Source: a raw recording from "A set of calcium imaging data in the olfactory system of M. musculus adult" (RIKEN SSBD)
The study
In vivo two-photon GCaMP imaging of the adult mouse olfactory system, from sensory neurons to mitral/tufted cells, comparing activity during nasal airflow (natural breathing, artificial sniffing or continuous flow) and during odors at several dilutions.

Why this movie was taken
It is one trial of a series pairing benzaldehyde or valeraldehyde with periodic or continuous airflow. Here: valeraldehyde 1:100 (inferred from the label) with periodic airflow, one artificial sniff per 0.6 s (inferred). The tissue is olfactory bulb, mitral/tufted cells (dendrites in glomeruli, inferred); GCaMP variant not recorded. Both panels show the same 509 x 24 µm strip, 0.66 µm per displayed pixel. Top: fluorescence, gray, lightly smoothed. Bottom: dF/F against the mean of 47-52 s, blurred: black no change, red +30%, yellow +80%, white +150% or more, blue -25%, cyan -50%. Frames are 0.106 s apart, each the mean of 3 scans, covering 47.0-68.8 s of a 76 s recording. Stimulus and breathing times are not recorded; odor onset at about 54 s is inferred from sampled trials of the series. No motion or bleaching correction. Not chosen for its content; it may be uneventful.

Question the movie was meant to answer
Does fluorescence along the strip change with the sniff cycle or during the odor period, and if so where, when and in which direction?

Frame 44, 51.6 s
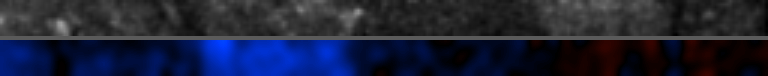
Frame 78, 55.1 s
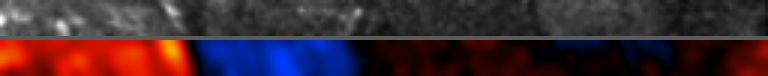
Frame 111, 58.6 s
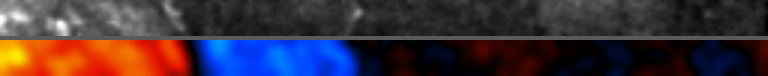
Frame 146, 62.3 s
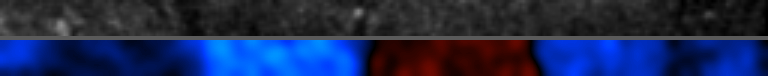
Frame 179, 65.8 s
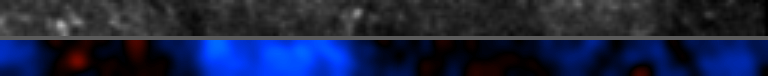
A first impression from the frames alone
Valeraldehyde silences the glomerulus most responsive to airflow for the whole odor period, and bursts resume within about one sniff of odor end. Seen: bursts swinging about -20% to +20% every 0.6 s stop after a small peak near 54.6 s. The tufts sit 25-30% below their mean until about 60.7 s and are bursting again by 61.3 s, while the second glomerulus keeps its rhythm. Known: interneurons give selective lateral inhibition, and some odors antagonise receptors. Inference: airflow-evoked output is gated by odor through a specific inhibitory source, or odor blocks the mechanical response of this receptor's neurons. The notes' comparison trials (benzaldehyde driving the inner neighbour harder without silencing; continuous-flow valeraldehyde exciting this glomerulus at first) fit neither simple neighbour inhibition nor pure receptor suppression.

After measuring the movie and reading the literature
One odor silences an airflow-driven spot in smell centre
In one mouse olfactory-bulb field, a cluster of nerve-cell branches that pulsed with every artificial sniff lost about nine tenths of its pulsing while the odor valeraldehyde was present, in both trials available and in neither benzaldehyde trial, and regained only about half of it before the movies ended; the cause is untested.

What caused this effect could not be tested: there is no odor-free switch, flow log, input imaging or blocker, and only one field, probably one animal. What is seen is clear but narrow.

One glomerulus, G1, brightens with every artificial sniff. With valeraldehyde under periodic airflow the pulsing nearly vanishes: in 8 of 8 odor cycles in each of 2 of 2 trials, every cycle is far below the smallest of 11 pre-odor cycles (9-25 against 155; 7-18 against 123). Benzaldehyde weakens but does not silence it (0 of 2). Brightness settles about 46-55% below its mean, not 25-30%. Bursts restart early, but 0 of 12 later cycles in either trial regain pre-odor size, so 'resume within a sniff' holds for timing, not strength.

Could processing make this? The gray panel shows it without the dF/F division. Three-scan averaging gives 5-6 frames per cycle, enough to see the rhythm, which is plain before odor and under benzaldehyde; faster or very brief events could be missed. Absolute percentages depend on detector offset. The excerpt ends at 68.8 of 76 s, so full recovery is not seen. Tissue shift is below 0.1 um and saturation negligible.

Is it the odor? All periodic trials show a re-phasing at onset, so delivery disturbs flow, yet only valeraldehyde silences. Odor pulses continue in the left territory, so air still moves; but no airflow-only region stays unchanged, and a fault in the valeraldehyde line remains possible.

What does it? Strength of the bordering excited territory does not predict it. Selective inhibition and reduced sensory drive both fit. PMC8059884, the nearest paper I opened, found mitral/tufted suppression nearly always matched by reduced glutamate, a slight reason to favour reduced drive.

Several measurements count against a simple account. Under continuous flow valeraldehyde does not silence G1 (cycles of 42-79, against 129-164 with benzaldehyde) and G1 stays well above its silenced level. Its post-odor fall is larger after benzaldehyde there. G1 leads the left territory at onset in both trials, suggesting a flow response, but its lags differ from periodic trials and G3 leads too in one. Benzaldehyde transiently lowers G1 at onset.

Odor suppression of mitral/tufted output and airflow-driven activity are both known. Left as new is one glomerulus in which one odor nearly abolishes the airflow rhythm, then leaves it half recovered. The probable source, Iwata 2017, was unavailable and may plot it.

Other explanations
1. Selective inhibition from a specific source, seen or unseen: about 32%. Simple 'neighbour strength' inhibition is disfavoured: the left territory rises +161 to +209% with benzaldehyde and +88 to +121% with valeraldehyde, yet only valeraldehyde silences G1.
2. Reduced sensory drive (receptor inhibition): about 38%; untested, no input imaging.
3. Very strong odor excitation, then adaptation or depolarisation block: G1 shows no rise above its usual peaks before falling (264 and 239 a.u., against earlier peaks of 304 and 271). A brief rise could be hidden by 0.1 s averaging. G2 with benzaldehyde does rise first and then drop in 130 but not lastingly in 131. About 12%.
4. Altered nasal flow or a fault of the valeraldehyde line: odor pulses persist, so flow is not stopped, but every region still rhythmic with valeraldehyde is or may be odor-driven; there is no unchanged airflow-only control. About 12%.
5. Movement or defocus: XY shift below 0.1 um; slight axial drift is not measurable, but rhythm returns. About 3%.
6. Display or averaging: see full report; about 1%. The remainder is other causes.

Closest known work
Nearest opened: PMC8059884 (passages read): glutamate and calcium imaging of mitral/tufted glomeruli; suppressive responses were sparse and nearly always came with reduced glutamate. Same: odor suppression of ongoing output. Left as new: near-total loss of an imposed airflow rhythm in one glomerulus, odor-specific within the field, with half recovery.
PMC6597857 (passages read): artificial inhalation at 0.25 Hz; suppression in 9% of mitral and 2% of superficial tufted cell-odor responses; says earlier work found more at 2 Hz. Differs: cells, not a strongly airflow-driven glomerulus.
PMC11908152 (passages read): some mitral/tufted glomeruli are exclusively suppressed by odor. Differs: awake, no imposed flow rhythm.
PMC7335155 (passages read): odor antagonism in sensory neurons, inhibitory responses mentioned; valeraldehyde in its panel. Differs: input side, odor-odor.
PMC13116878 (passages read): airflow contributes to basal glomerular activity, so odors can produce graded decreases; summarises Iwata 2017.
PMC6367436 (passages read): strong lateral inhibition from few scattered glomeruli (about 5%).
Not open: Economo 2016 (PMC6474342), Xu 2020 (PMC7443284). Inagaki 2020 known only through citations and its title, 'Widespread inhibition, antagonism, and synergy in mouse olfactory sensory neurons in vivo'.

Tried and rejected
Lateral motion: at most 0.2 display px. Saturation: negligible. Silencing of one bright process only: rejected, the whole width falls. Neighbour-strength inhibition: disfavoured by benzaldehyde trials. A 0.615 s period in the first phase table made phases drift; redone at 0.6005 s, and only those are used. G3 as an unaffected airflow control: rejected, its phase jumps. The first G1 peak under continuous flow as proof of a flow response: weakened, because G3 also precedes the left territory in 133 and the lags differ. A lasting valeraldehyde-specific after-effect in both flow regimes: not supported by 133. Two-exponential decay fit: slow constant 1.3 and 3.6 s, unstable, not interpreted.

